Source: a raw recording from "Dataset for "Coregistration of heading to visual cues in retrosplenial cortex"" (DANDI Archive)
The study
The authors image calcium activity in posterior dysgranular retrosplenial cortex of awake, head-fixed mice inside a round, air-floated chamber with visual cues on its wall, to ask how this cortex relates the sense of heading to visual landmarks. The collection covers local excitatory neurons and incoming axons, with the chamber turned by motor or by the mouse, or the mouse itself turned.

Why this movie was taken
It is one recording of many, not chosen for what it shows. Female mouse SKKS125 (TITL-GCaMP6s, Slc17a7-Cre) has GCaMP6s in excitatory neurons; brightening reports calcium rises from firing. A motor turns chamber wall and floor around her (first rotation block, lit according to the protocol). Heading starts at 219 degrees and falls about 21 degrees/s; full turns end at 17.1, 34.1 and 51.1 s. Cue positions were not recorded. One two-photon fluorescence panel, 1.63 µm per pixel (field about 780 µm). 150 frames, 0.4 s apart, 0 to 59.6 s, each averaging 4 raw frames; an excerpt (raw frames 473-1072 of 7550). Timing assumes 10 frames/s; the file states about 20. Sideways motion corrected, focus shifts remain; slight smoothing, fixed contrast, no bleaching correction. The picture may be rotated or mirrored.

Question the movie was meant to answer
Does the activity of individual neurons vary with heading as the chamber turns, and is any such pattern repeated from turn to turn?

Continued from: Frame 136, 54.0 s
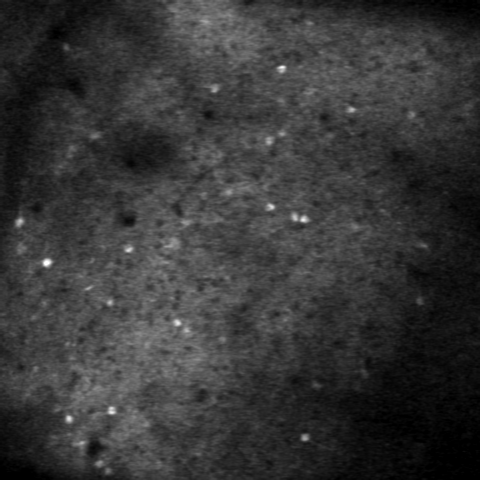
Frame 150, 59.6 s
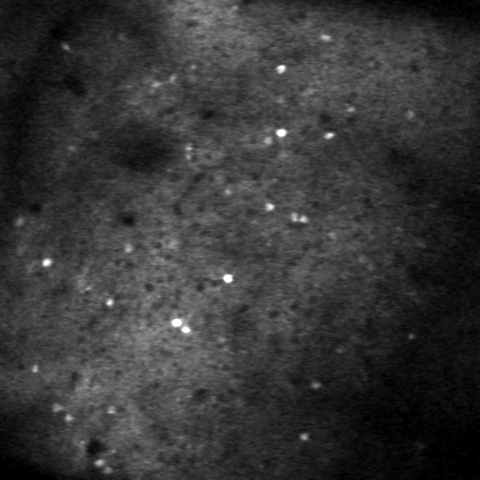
One neuron between the central cluster and the lower-central pair has probably fired strongly and kept firing: absent at 54.8 s (heading about 141 degrees), it is bright at 55.2 s and saturated by 56.0 s, and it stays bright while its surroundings fade and return. Its position is that of the neuron that burst at 18.0–18.4 s, near 200 degrees, and was already bright at 0 s near 219, so it has fired at different headings on different turns.

The partial return of the tissue briefly reverses, dimming both the central and lower-central pairs by 56.8 s, and then resumes from 57.6 s. By 59 s the dark profiles approach those of the second turn. This timing still does not tie movement to heading: near these headings the tissue was entering the shifted depth on the first turn, steady on the second, displaced on the third, and is leaving it now.

A neuron beyond the central cluster becomes very bright between 57.6 and 58.8 s (about 82 to 57 degrees), and the lower-central pair regains its full brightness. Both were bright whenever the earlier depth was in view, and other distant somata strengthen with them, so refocusing explains these rises most simply. Individual activity varies, but no heading preference is established across turns.

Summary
In posterior dysgranular retrosplenial cortex, spikes let calcium into excitatory neurons, and GCaMP6s brightens, then fades over a second or more. As the chamber turned, sparse, scattered neurons brightened at different times while neighbours often held steady, as expected of individual firing. The clearest probable bursts came at 18.0–18.4 s and again at 54.8–56.0 s in one neuron between the central cluster and lower-central pair, and at 27.2 s in a neuron beside that pair. Several central neurons also rose nearly together at 30.4–31.6 s.

The cortex probably also moved in depth, carrying neurons out of the imaged plane and back. The plane left its opening depth from about 4 s, settled at a shifted depth by 7 s, and returned at 14–16 s to a view near, but not identical to, the first. A partial slip came at 27–28 s. After an abrupt excursion near 33 s, the shifted depth came back and largely held until about 57.6 s, with partial recovery from 51 s. Reappearing dark profiles, vessels and processes favour movement over shared silence.

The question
The movie answers partly. Individual activity very probably varies: the bursts at 18.0 and 27.2 s each took one frame while neighbours held. Repetition by heading is not established, and several cells argue against it. The neuron that burst near 200 degrees on the second turn was already bright at 219 on the first and fired near 130 on the fourth. The one that burst near 5 degrees at 27.2 s had been bright from 219 to about 120 on the first turn and dark there on the second. A far-field soma switched on near 205, then near 332. These comparisons cross different depths. A fairer one, the 9.6–11.2 s transient, was not repeated near 44–46 s at nearly the same depth. The closest possible repeats are two somata: one rose at 19.2 and 53.6 s (174 and 166 degrees), the other at 16.4–17.6 and 51.2–52.0 s. Both coincided roughly with neurons returning to view. Few turns, with missing cells, cannot exclude tuning.

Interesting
1. The plane changed at different headings on different turns: near 130–90 degrees on the first, only partly near 0 on the second, and near 240–210 on the third, lasting into the fourth. Another motor-turn recording from this mouse also shows abrupt changes without an obvious one-turn rhythm. Bracing or running could displace the brain at irregular times. I am fairly confident of the movement, not of its cause. Body video and fast volumetric imaging with a calcium-independent marker could test it.

2. One side-edge neuron stays bright in every frame, even at 13.6 s. It may fire persistently, express much sensor or have poor calcium control. Its centre is saturated throughout, yet its bright area varies about twofold, so modulation or focus changes may be hidden. Unsaturated raw traces, a static co-label and targeted electrical recording would help.

3. After the probable bursts at 18.4 and 27.2 s, thin processes faded while their somata stayed bright. Dendrites may clear calcium faster because of their high surface-to-volume ratio. Confidence is low, since refocusing or saturation of the somata could do this. Fast two-plane imaging during evoked spikes, with a structural label, could separate these.

